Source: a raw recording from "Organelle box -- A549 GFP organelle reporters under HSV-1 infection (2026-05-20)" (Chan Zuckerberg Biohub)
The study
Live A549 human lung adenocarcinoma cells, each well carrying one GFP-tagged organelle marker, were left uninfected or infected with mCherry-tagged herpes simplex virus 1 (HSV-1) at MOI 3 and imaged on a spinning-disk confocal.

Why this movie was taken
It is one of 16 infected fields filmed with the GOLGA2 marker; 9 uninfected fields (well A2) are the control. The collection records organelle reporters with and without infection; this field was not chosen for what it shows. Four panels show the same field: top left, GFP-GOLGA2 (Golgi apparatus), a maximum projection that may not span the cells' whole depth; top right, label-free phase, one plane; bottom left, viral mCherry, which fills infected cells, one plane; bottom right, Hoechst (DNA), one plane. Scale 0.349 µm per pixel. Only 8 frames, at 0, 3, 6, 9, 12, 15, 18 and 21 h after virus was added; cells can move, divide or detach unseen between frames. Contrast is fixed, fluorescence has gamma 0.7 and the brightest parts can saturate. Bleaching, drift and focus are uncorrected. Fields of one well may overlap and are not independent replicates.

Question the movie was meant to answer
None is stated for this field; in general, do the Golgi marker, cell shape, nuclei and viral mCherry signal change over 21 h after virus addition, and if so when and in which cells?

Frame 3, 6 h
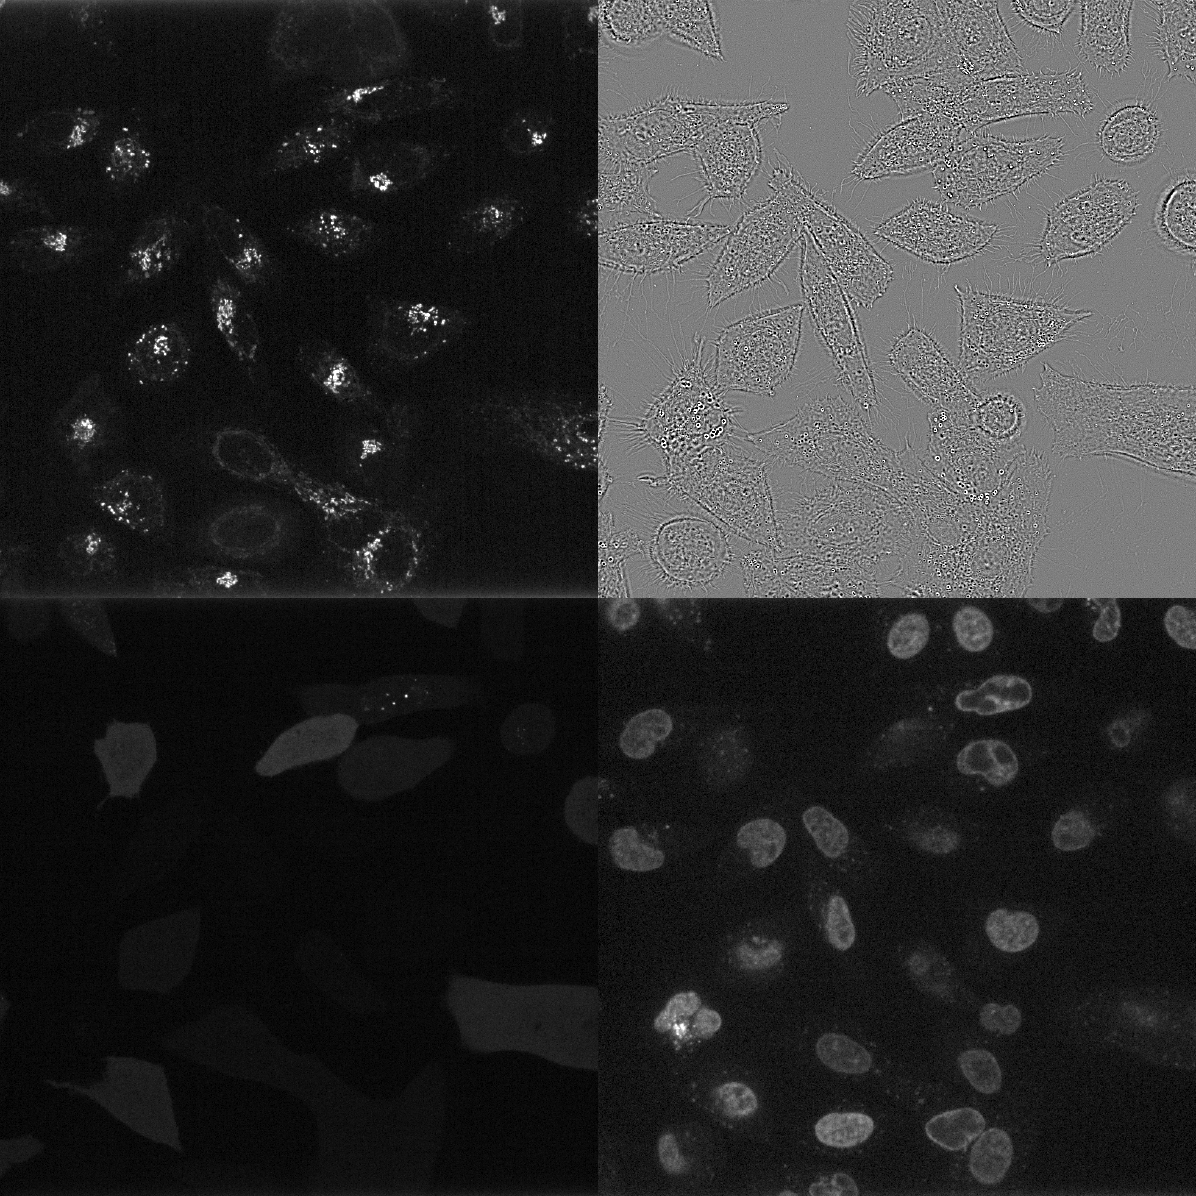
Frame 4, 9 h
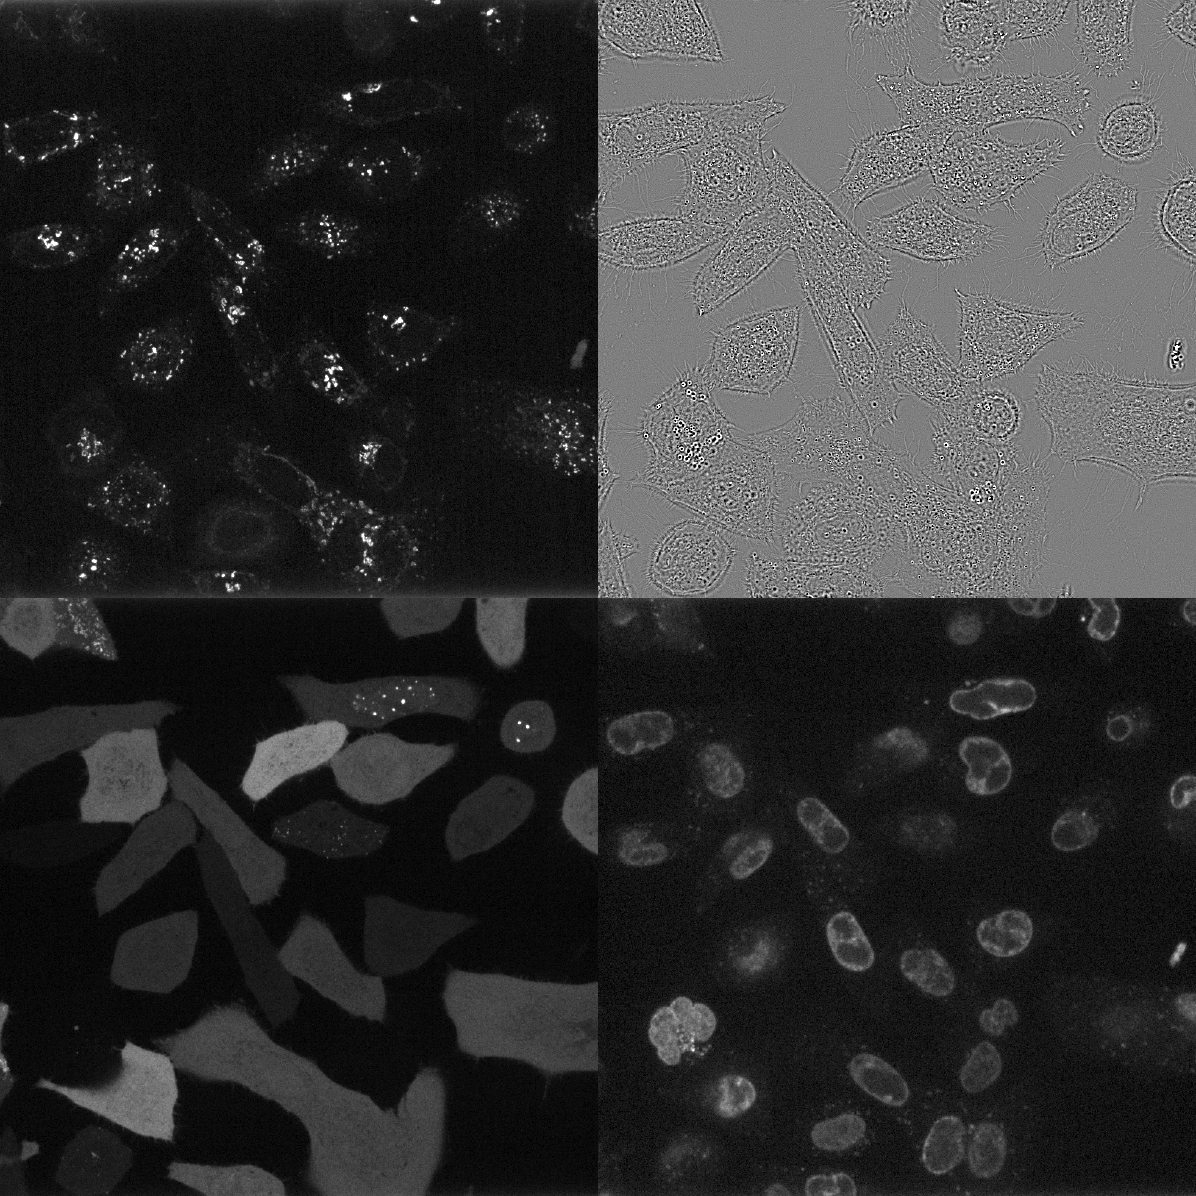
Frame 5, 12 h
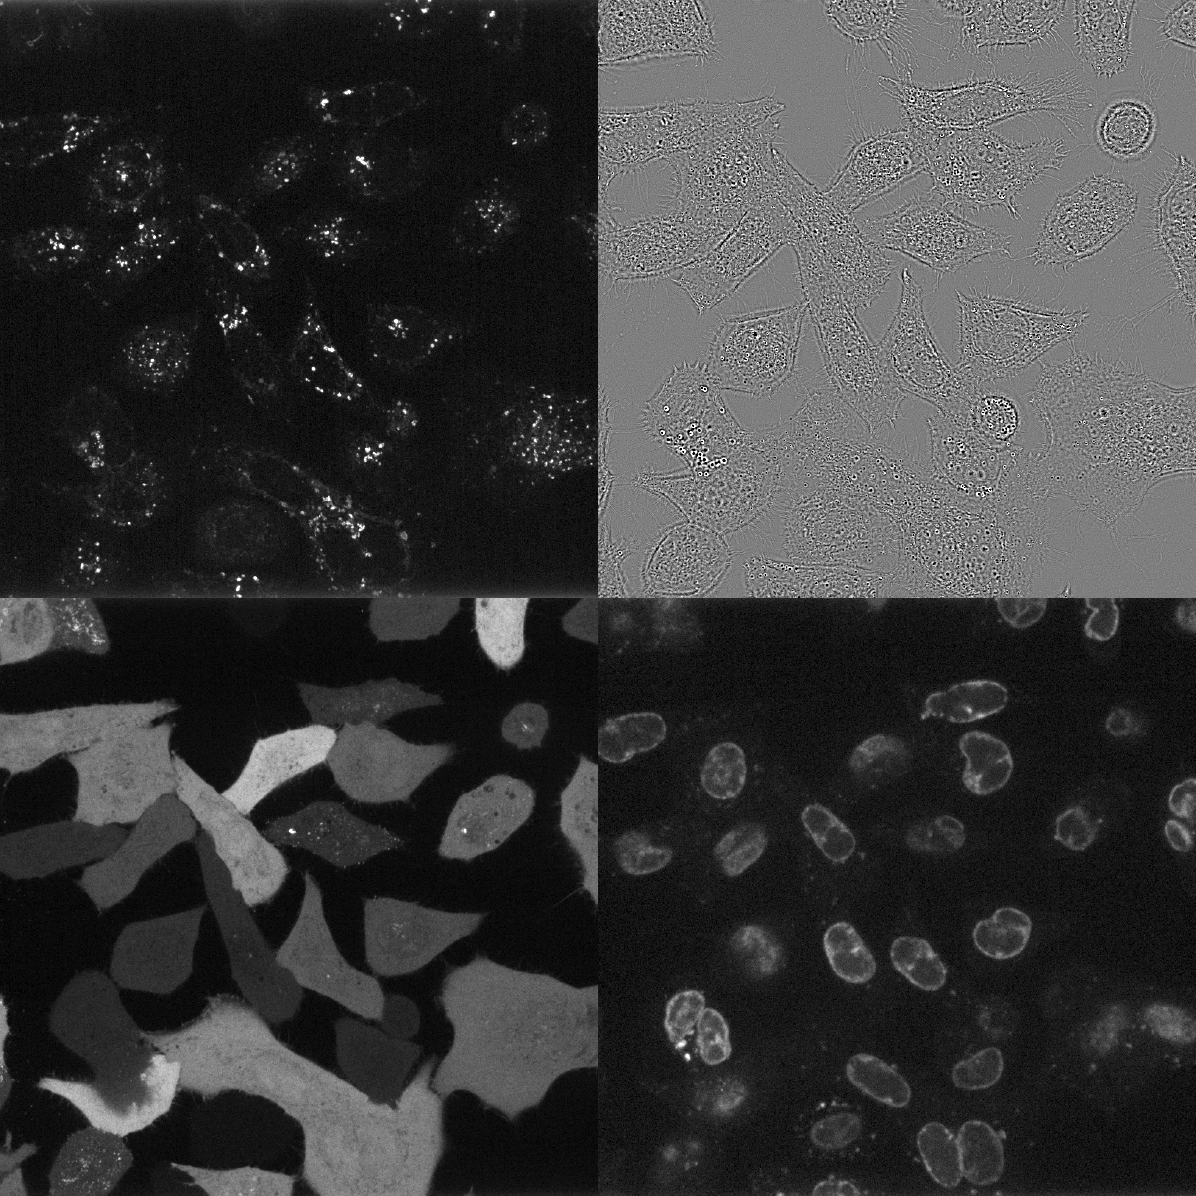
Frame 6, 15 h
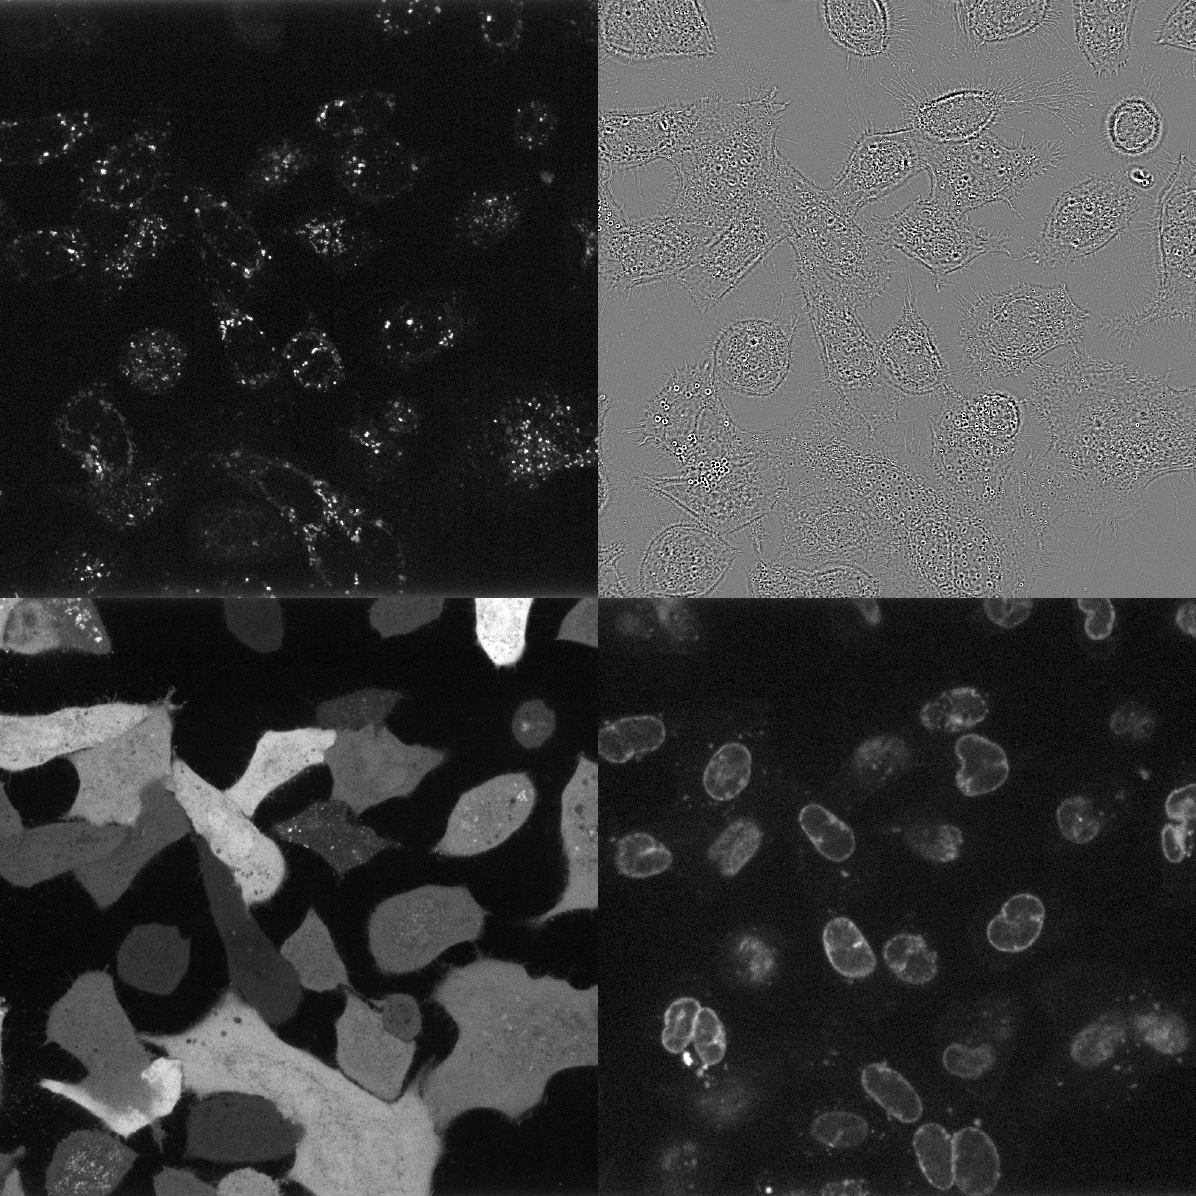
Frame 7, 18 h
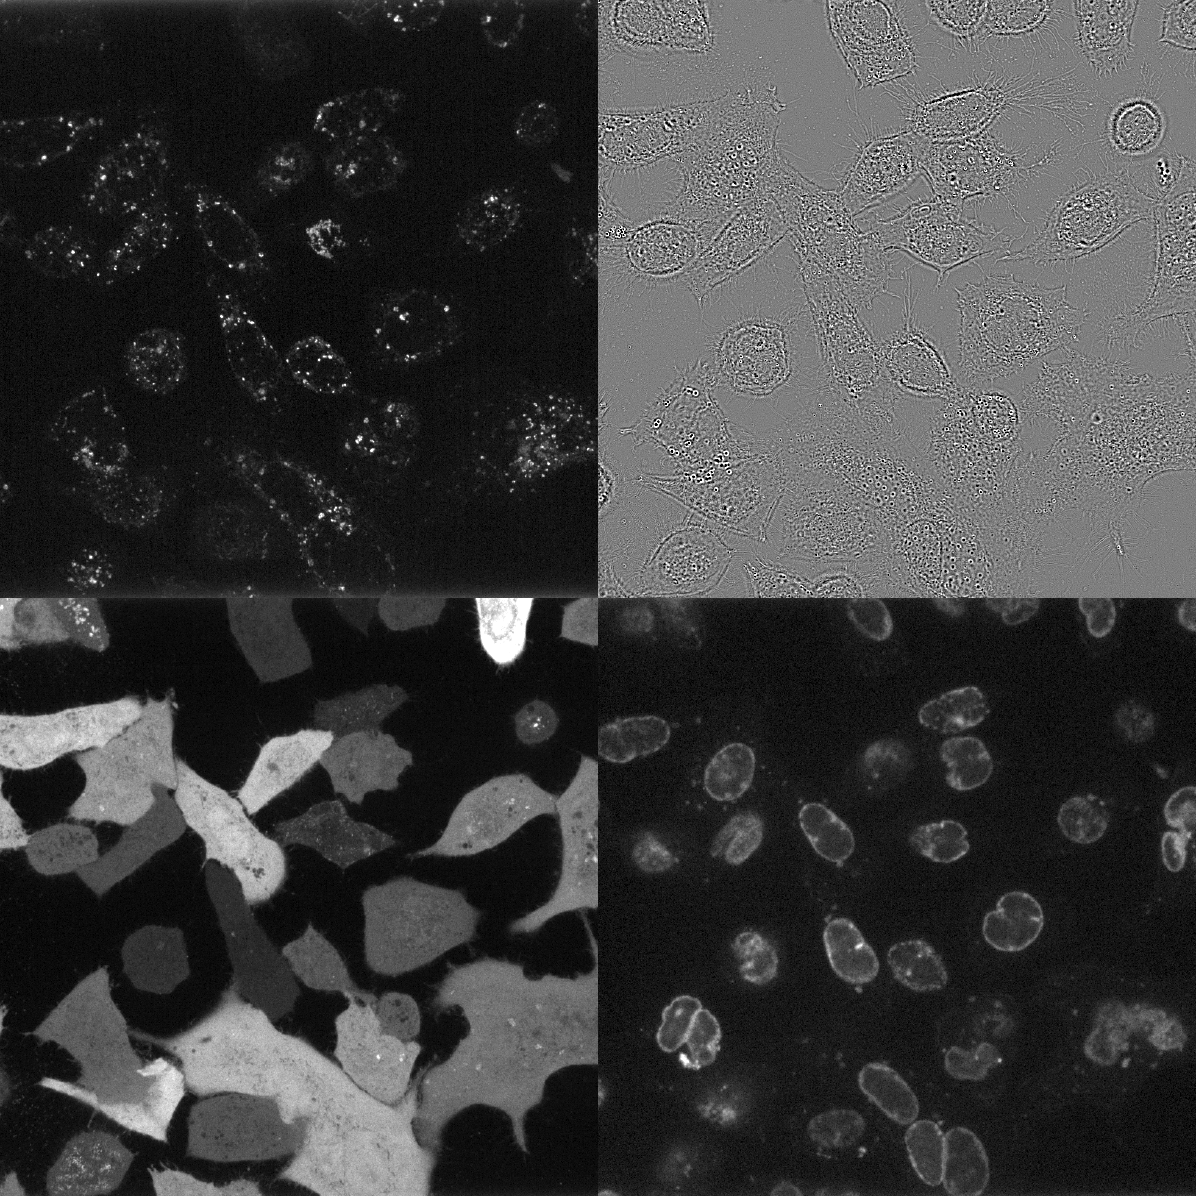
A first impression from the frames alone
Cells with punctate viral mCherry tend to have low diffuse mCherry, as if there were two output modes. Most infected cells fill evenly, but a minority carry bright mCherry puncta. Four clear examples (elongated upper, speckled central, round right-hand, upper-left corner) have modest or low diffuse signal, and the two central/upper ones stay dim to 21 h while smooth neighbours climb several-fold. The puncta lie over the nucleus in some and in the cytoplasm in others. This could reflect sequestration of the fluorescent protein, a different viral genotype or fusion product in some cells, aborted late expression, or host aggregation or autophagy of viral protein. The rule is not absolute: the bright right-hand oval and the polygonal cell gain puncta late, and a dim background makes puncta easier to see.

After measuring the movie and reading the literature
Viral red dots are not tied to dimness
In a minority of herpes-infected cells the viral red protein also gathers into bright dots, often inside the nucleus, but across four fields of one well these cells were not consistently dimmer than their evenly filled neighbours.

What cannot be tested comes first: the mCherry construct is not named and there is no capsid, ICP8 or autophagy stain, so what the dots are is inference. All infected fields are one well.

Seen: most infected cells fill evenly with mCherry and a minority also carry bright dots. The dots are genuine. The detector finds none in 16 frames of two uninfected fields, nor at 0-3 h in four infected fields, despite abundant GFP-Golgi spots. They recur in three of three other infected fields.

The proposed rule, that dotted cells make little diffuse mCherry, does not hold up. The four cells named by the first reader do stay modest, but some smooth cells are dimmer. Across four fields, dotted cells were 6 of 58 at 9 h and 25 of 83 at 21 h, and were not significantly dimmer at any time. Adding dim cells that the segmentation had missed gave 7 of 79 at 9 h, again without difference. Synthetic dots were recovered at 0.95-1.0 in dim and 0.81-0.86 in bright cells.

Some results lean the other way. The late excess of dots in bright cells appears only with an absolute threshold and vanishes when dots are scored relative to background; the strictest relative score leans towards dim cells without significance. Of eight tracked dotted cells, at least two whose signal rose most were multinucleate or merging. Dotted cells rose 2.1-fold and others 2.5-fold, p=0.50. Early numbers are small, so a weak effect is possible.

The dots are not one class. At 9 h about 10 of 20 dotted segments had most dots over the nucleus, scored by eye and unblinded; the others were mainly cytoplasmic or mixed. In one merging pair many fine nuclear dots became fewer, larger bodies, and dots lined cell borders. In the elongated cell the bright nuclear dots mostly went between 9 and 12 h; a shift out of the single plane could do that.

I infer that the nuclear dots are aggregates of a tagged viral structural protein, the nearest precedent being nuclear aggregates of fluorescent VP26 (PMC3432071; review). Cytoplasmic dots may be autophagic mCherry or assembly sites. A mixed-reporter stock remains possible.

Image processing: mCherry is a single plane, not a projection, so depth summing cannot make the dots, but the plane can hide them. Gamma was inverted; downsampling, compression and clipping blunt amplitudes. Choosing a few vivid cells can create the apparent rule. I found no report relating dots to diffuse level; the finding is ordinary heterogeneity in a reporter.

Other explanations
1. Two discrete output modes with low diffuse yield in punctate cells: not supported. For: the four named cells; relative >=1x scoring leans this way (not significant; p 0.20 at 9 h). Against: pooled tests; a punctate mononucleate-looking cell in B_2_12 rose from 2.7 to 29.1. About 0.08.

2. Mixed reporter genotypes (for example capsid fusion plus free filler): would explain why most cells are smooth and some have both; no direct test possible. About 0.2, and compatible with the capsid-like reading.

3. Autophagic/lysosomal accumulation or self-aggregation of mCherry: fits cytoplasmic spots (about half of the 20 segments at 9 h); does not readily explain nuclear dots at 6-9 h. About 0.35 for that class.

4. Golgi-associated assembly: excess overlap with GFP is weak (non-nuclear 0.11-0.20 vs 0.05-0.10 shifted in several field-times, none in others), and a GFP projection against one mCherry plane cannot settle it.

5. Bleed-through, autofluorescence, hot pixels: 0 spots in 16 uninfected frames; excluded as main source.

6. Focus: one mCherry plane. Can miss spots or make them seem to disappear; it cannot be excluded for the elongated cell, though its Hoechst outline remains visible.

7. Cell fusion/overlap: affects at least two of eight tracked punctate cells and inflates their rise.

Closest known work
Nearest: PMC3432071 (opened, passages). FP-tagged HSV-1 VP26 forms nuclear aggregates that depend on FP, tag position, cell type and stage; mRFP aggregates least; cytoplasmic tagged capsids also seen. Same: nuclear foci in infected cells. Different: known capsid fusion; here the construct is unknown and cells also fill diffusely. Left as new: only the count showing that puncta are not tied to low diffuse signal in this dataset.

PMC4664988 (opened, passages): review; nuclear capsid-protein aggregates as dead-end aggregates, dependent on expression and FP dimerization; recombination between homologous FPs.

PMC3116869 (abstract only): PRV VP26-mRFP accumulates in nuclei while another reporter fills the cell; bears on the mixed-reporter rival.

PMC7948757 (opened, passages): gC-mCherry HSV-1 is juxtanuclear then spreads, with large cell-to-cell stage variation; not intranuclear foci.

PMC13399571 (opened, passages): mCherry puncta with LC3B, and nuclear mCherry, in uninfected HeLa/HepG2.

No paper found relating puncta to diffuse reporter level.

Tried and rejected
- Negative relation at absolute thresholds 10, 15, 20, 12, 20, 30 and relative 0.5x, 1x: none significant.
- My own earlier reading that dotted cells are brighter late: not robust to relative scoring, withdrawn as a claim.
- My earlier 'more than fivefold' tracked examples: both are multinucleate or merging, withdrawn.
- My earlier tight nuclear boxes favoured nuclear spots; all-segment scoring gives about 10/20. Pooled automatic nuclear fractions 0.04-0.53 against area expectation 0.06-0.41, below expectation in main at 15 h (masks missed nuclei).
- Hoechst depletion at the spots is not general: 0.68-0.79 of nuclear mean in three cells at 6-9 h, 0.89-1.02 in others.
- First detector picked up edges and texture and was replaced; first injection run crashed, rerun in a check.

